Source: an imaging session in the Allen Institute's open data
# Moving dots change a mouse's pace, and area PM reports what has just vanished

This mouse had no task and earned no reward, yet the dots on its screen changed how fast it ran. When a wide field of dots drifted toward its nose, it sped up to 35 cm/s. When the field drifted toward its tail, it ran at 22 cm/s, about its pace in front of a blank screen.

Meanwhile, neurons in the posteromedial visual area (PM) divided the same scenes four ways. Some fired for a small patch of dots and fell almost silent when a background was added. Others fired for the background. Two further groups waited until the dots had gone, then signalled whether a patch or a field had vanished and, for fields, which way it had been moving. More than a quarter of PM's classifiable cells did their main work in the half second between stimuli.

## The circuit and the experiment

Motion across the retina has two sources. An object moves a small part of the image, while the animal's own movement shifts nearly all of it. Visual circuits can tell these apart by comparing a cell's receptive field, the region of space that drives it, with the region around it. In the mouse, primary visual cortex (V1) feeds a ring of higher areas that includes PM, the lateromedial area (LM) and the rostrolateral area (RL). Earlier imaging found PM more responsive to coherent dot motion than V1 or LM (Sit and Goard, 2020).

Here, 740 excitatory neurons carrying the calcium indicator GCaMP6f were imaged together in these four areas, at depths of about 165 and 265 µm. The mouse was a 4.5-month-old male, head-fixed on a running disc. After receptive-field mapping, gratings and blank screens, it saw 2,024 dot displays over 51 minutes. Each lasted one second and was followed by a half-second gap.

A display was a central patch alone, a wide field alone, or a patch moving one way inside a field moving another. The last kind was the commonest, and results for "fields" generally include it. The patch was about an eighth as wide as the field. The screen behind the dots appears to have been black, so a field also added far more light than a patch, and its end was a sudden dimming. Usually 60% or 100% of the dots moved together, a proportion called coherence; on a few trials none did. "Noseward" and "tailward" below assume the standard arrangement, with the screen facing the right eye.

The four sites looked at different places. Receptive fields in PM (143 cells) and LM (147 cells) clustered on and around the patch. Those in V1 (223 cells) lay about 30° to one side, so V1 mostly saw the background. Only 3 of 227 RL cells had a mappable receptive field, and that site may have been looking elsewhere. Differences between areas therefore partly reflect where each was aimed. All measurements come from this one session, in which eye tracking failed.

## 1. Wide-field motion changed running within half a second

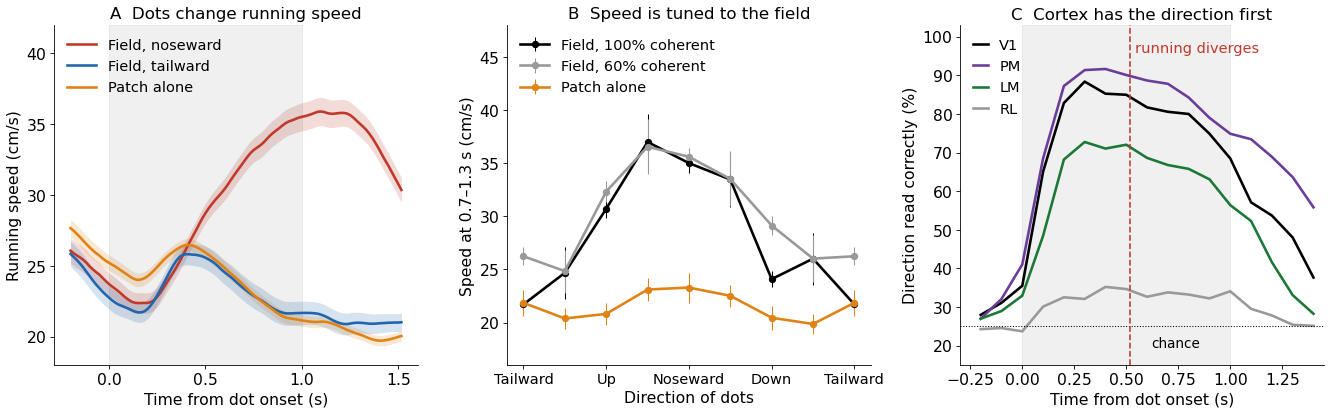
*Running speed by stimulus (A, B), and how well each area's activity identifies which of four directions a field is moving in (C). Grey shading marks the dots; bands and bars are standard errors. Smoothing in time makes the curves in C start to rise slightly early.*

The mouse ran for 97% of the session and covered about a kilometre. It entered the average field trial at about 24 cm/s. A second later it was running at 35 cm/s if fully coherent dots moved noseward, 31 if they moved up, 24 if down and 22 if tailward. It accelerated on 84% of noseward trials and 36% of tailward trials. The two speed curves separated about 0.5 s after the dots appeared. In all, the display accounted for a fifth of the variation in speed from trial to trial.

Part of the effect needed no direction at all. A field of incoherent dots raised speed to 31 cm/s, whereas the lone patch left it at 21. Tailward motion cancelled that rise in proportion to its coherence: speed was 31 cm/s at zero coherence, 26 at 60% and 22 at 100%. The direction of the patch had no reliable effect. The noseward advantage persisted through the session but varied widely, and shrank from about 16 to 6 cm/s during spells of slow running.

People are known to adjust their walking speed to optic flow automatically, and this looks like a similar stabilising response. Forward running normally sweeps the scene tailward, so noseward flow suggests that the body is slipping backward. A plausible guess is that a wide, bright display excites running in general, while flow consistent with forward travel applies a brake. An attempt to turn with the dots could also have changed the disc's speed.

Full-screen gratings had a very different effect. The mouse stopped within five seconds of the first one and resumed steady running only about 30 s after the two-minute block ended. This happened once, and may have been a freezing response to novelty. The first grating drove V1, PM and LM five to nine times as strongly as the average later one, a drop that could reflect the halt in running as well as adaptation.

## 2. Cortex carried the direction before the legs responded

Between 0.05 and 0.35 s after onset, PM activity identified which of four directions a fully coherent field was moving in on 90% of held-out trials. V1 reached 87%, LM 72% and RL 31%, against a chance level of 25%. Running speed at that time carried no information about direction. Nor did the later speed differences create the tuning: V1 and PM each reached 97% over the whole stimulus on trials matched for speed.

Early cortical activity said little, however, about how hard the mouse would run on a given trial. Once the stimulus and recent speed were allowed for, the first 0.3 s of activity in all four areas predicted about 4% of the remaining variation (correlation 0.20). That exceeded chance, but activity before the dots appeared already gave a correlation between 0.1 and 0.2.

These cells thus supply a timely description of the motion, with little sign of a motor command in their early response. Subcortical pathways also detect wide-field motion and could drive the change in running without them.

## 3. PM split the scene by size and by time

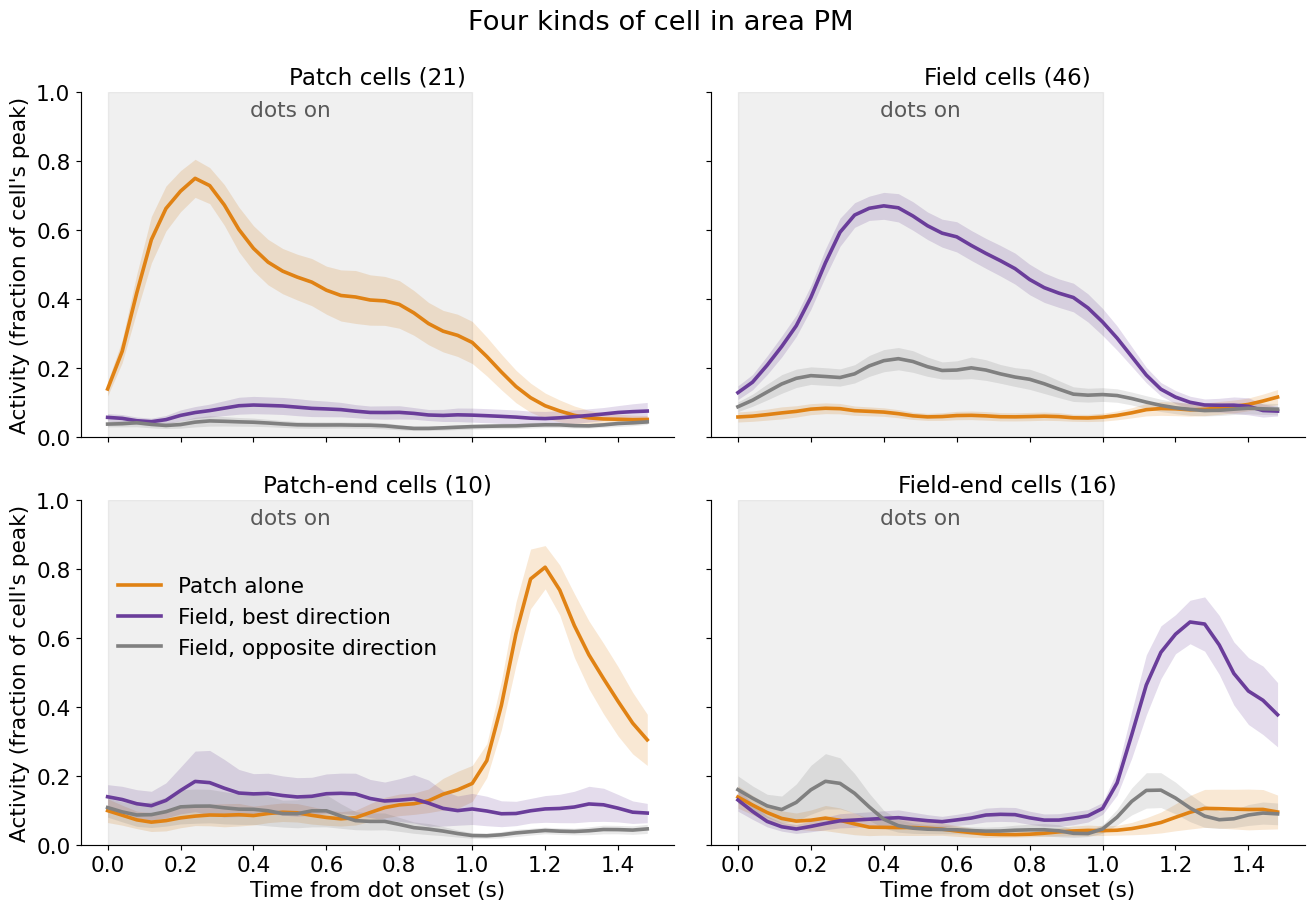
*Average activity, inferred from calcium, in four groups of PM cells. Each cell's best field direction was chosen on separate trials from those plotted.*

Of 143 PM cells, 93 fell into four groups according to the event that drove them best. There were 21 patch cells, 46 field cells, 10 patch-end cells and 16 field-end cells. Among 70 cells that could be classified in each of two independent halves of the trials, 67 received the same label twice.

The division by size was sharp. Of 74 PM cells that responded reliably while dots were present, only 4 responded to the patch and to their best field within a factor of two of each other. In LM, 16 of 68 did. Patch cells peaked about 0.25 s after onset and field cells at about 0.4 s. Field cells were mostly tuned for direction (39 of 46), and the lone patch gave them only 5% of their best response.

Geometry probably explains part of the split. In the minority that could be mapped, the receptive fields of patch cells lay a median 14° from the screen centre, and those of field cells 28°. Geometry does not explain why patch cells ignored a field that covered their receptive fields too.

The deeper PM plane held unusually large neurons. They measured a median 18 µm across, against 13 µm in the plane above, and their largest calcium signals were about four times as big. All four groups occurred among them, each peaking roughly 0.1 to 0.2 s later than its counterpart above. Their size suggests layer 5 output neurons despite a nominal depth of only 275 µm. That identity is a guess, and slower calcium signals in large cells could contribute to the delay.

## 4. Every background of dots nearly silenced the patch cells

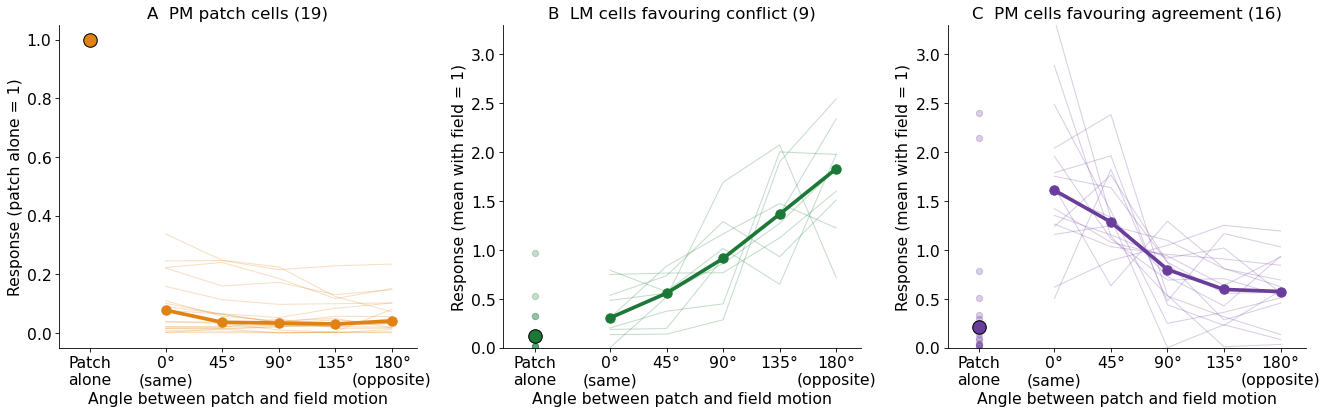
*Responses as the patch's direction departs from the field's. Cells were chosen on half the trials and measured on the rest, so counts differ from those for all trials. Thick lines are medians. Two patch-alone values in C lie above the scale.*

A cell built to detect moving objects might be expected to recover when the patch moves against its background. PM's patch cells did not. A uniform field left the median cell with 8% of its response to the patch alone. With patch and field moving in opposite directions, it kept 4%. A field of incoherent dots left 2%. Ten patch cells in LM behaved similarly, keeping about a tenth of their response.

The suppression was already complete in the first quarter second, before running had changed. It was just as strong for tailward fields, which produced the same running speed as the lone patch. The surrounding mesh of axons and dendrites brightened about equally for patch and field, so the selectivity belonged to the cells themselves. They also answered an incoherent patch as strongly as a coherent one. What they chiefly signalled was something small on an otherwise empty screen.

The likely mechanism is inhibition pooled over a wide region and over all directions, driven by the field's light as well as its motion. In V1, somatostatin interneurons are known to supply surround suppression (Adesnik and colleagues, 2012). PM could use a similar circuit or inherit the effect from its inputs. The strength is nevertheless surprising. With gratings, PM has been reported to show less surround suppression than V1 (Murgas and colleagues, 2020), and running weakens suppression in V1 (Ayaz and colleagues, 2013). Here a minority of PM cells were almost totally suppressed in an animal that hardly stopped.

## 5. Other cells compared the patch with the field

The patch was not lost when a background appeared. In LM, 15 cells responded more as the angle between patch and field motion widened, and 14 responded less. PM had 10 and 20 such cells. Fewer than one of each kind per area was expected by chance. V1, looking away from the patch, had 4 and 1. PM leaned toward agreement, but the difference from LM was not statistically reliable.

Nine LM cells favouring conflict were identified on half the trials, and all nine kept that preference in the other half. Opposite motion drove them a median four times as strongly as uniform motion. Yet the lone patch gave only about a tenth of their response to opposite motion. Some depended mainly on a field moving in one particular direction and were then boosted by a patch moving against it. But 8 of the 15 favoured conflict against two or more field directions, so that their best patch direction shifted with the background. Running speed differed by only about 1 cm/s across these angles.

Excitatory cells in the superficial superior colliculus are known to be boosted by opposing motion in their surround (Barchini and colleagues, 2018). Most of the LM cells needed both parts of the display for a strong response. Those tied to one field direction may have receptive fields beside the patch, which then falls in a direction-tuned surround. The others may pool several such inputs and so signal relative motion more generally. Cells favouring agreement need nothing so elaborate: a conflicting patch may simply remove some of their preferred motion.

## 6. Field-end cells carried the direction that had just disappeared

Cells that fired mainly after the dots vanished made up 28% of classified cells in PM (26 of 93), against 8% in V1 and 9% in LM. PM's field-end cells peaked between 0.1 and 0.45 s into the gap. While the dots were present, they showed only a tenth of that activity.

Their bursts depended on what had come before. After motion opposite to its best direction, the median cell gave 15% of its best response. One large, deep neuron fired after 69% of fully coherent noseward fields and after only 2–7% of fields moving in the other three directions. Coherent motion was not required, however. That neuron also fired after about half of the incoherent fields, which gave the median cell 55% of its best response. These cells answered a field's disappearance, and its direction set how strongly.

From 0.2 to 0.5 s into the gap, PM activity still identified the vanished direction on 64% of trials, compared with 50% in V1 and 31% in LM. This was more than leftover calcium. The pattern that distinguished directions during the stimulus scored only about 40% in the gap. The 16 field-end cells alone scored 58%, and the 46 field cells 38%. Direction had largely passed to a different set of neurons.

Half the field-end cells preferred the end of noseward motion, which is also when the mouse slowed from a sprint. But braking did not explain them. Sharp decelerations outside the dot block evoked only 5% of their response, and PM still scored 62% on trials matched for speed. Eye movements at the end of the motion remain an untested alternative.

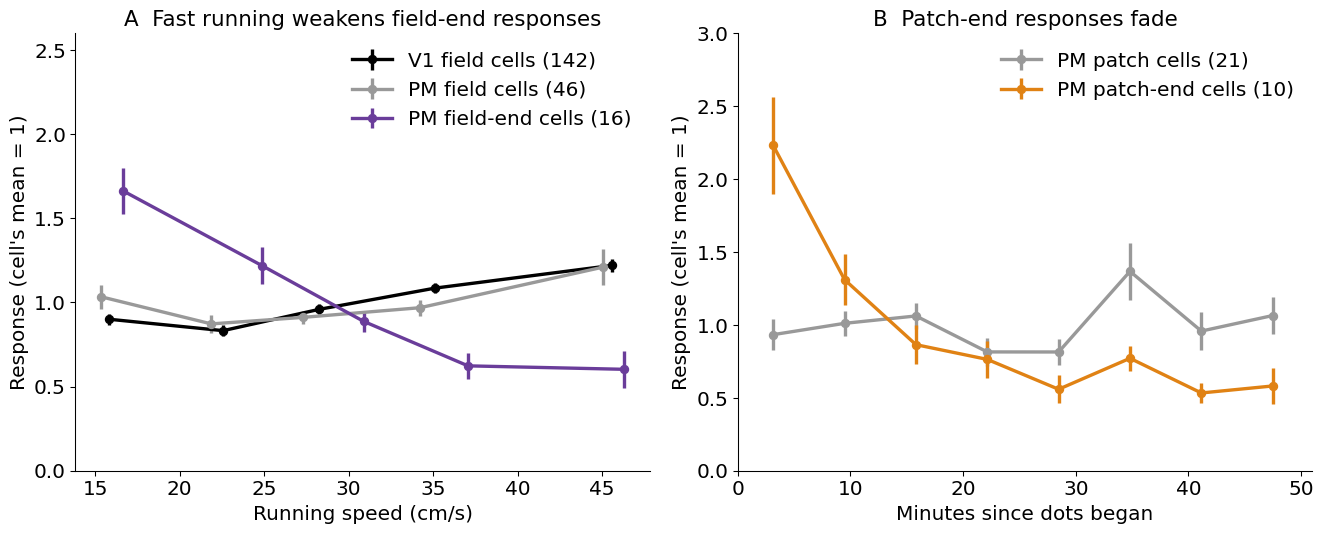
*A: responses to each cell's best stimulus at different running speeds. B: responses across the dot block. Points are means across cells, with standard errors.*

Fast running went with much weaker field-end responses. On the fastest third of trials, around 43 cm/s, the median cell gave a quarter of its response on the slowest third, around 20 cm/s. Thirteen of the 16 declined, while their baseline brightness stayed the same. Over a similar range, PM field cells changed little and V1 field cells gained about a third.

V1 cells are known to respond when visual flow suddenly halts, more strongly in running than in still mice (Muzzu and Saleem, 2021). Such signals are often read as a mismatch between expected and actual flow, although those authors attribute them to ordinary visual tuning. A mismatch signal should grow with speed and be strongest when tailward flow stops. These PM responses, to dots that vanished rather than halted, shrank with speed, and only 2 of 16 cells preferred the end of tailward flow.

One guess at the mechanism is rebound from direction-tuned inhibition, perhaps damped by arousal during fast running. Incoherent dots contain every direction and would partly engage it. The cells could instead be answering the screen's sudden dimming, with the preceding motion setting their sensitivity. A simple motion aftereffect fits less well. It predicts that a cell rebounding after one direction should be driven by the opposite one, and only 7 of the 16 leaned that way.

## 7. Patch-end cells faded while patch cells held steady

The most selective patch-end neuron fired after 89% of lone patches, roughly tripling its fluorescence. It fired after fewer than 1% of displays containing a field, although the dots at the centre vanished on those trials too. The background therefore vetoed the response to the patch's disappearance as well as to its arrival.

All ten patch-end cells weakened over the session, mostly in the first 15 minutes. In the last third of the dot block, the median cell gave 42% of its response in the first third. Patch cells in the same planes gave 105%. Baseline brightness in the fading cells changed by 4% or less, and average running speed was nearly identical early and late, which argues against bleaching, focus drift or tiring. Among eight cells picked for their late responses alone, six had also declined.

On a scale of seconds, repetition had the opposite effect. All ten cells responded more when the previous display had also been a lone patch, by a median factor of 1.8 compared with a preceding field. They were therefore not simply signalling that a patch was rare.

One guess is that two processes overlap. A wide field leaves suppression that lasts into the next trial, while hundreds of exposures slowly weaken whatever produces the rebound. Slow adaptation of the eye to the dark background could also contribute.

## What this suggests about PM

In this mouse, PM assigned small and wide motion to nearly separate cells, and did so again when the motion ended. The cells active during a stimulus were comparatively stable across running speeds and across the hour. The cells active afterwards depended strongly on the animal's pace or its recent experience. Those groups are small, 16 and 10 cells at one site, so their generality is unknown. If they are typical, PM's output just after a stimulus is a second description of it, carried by different neurons and weighted by the state of the animal.

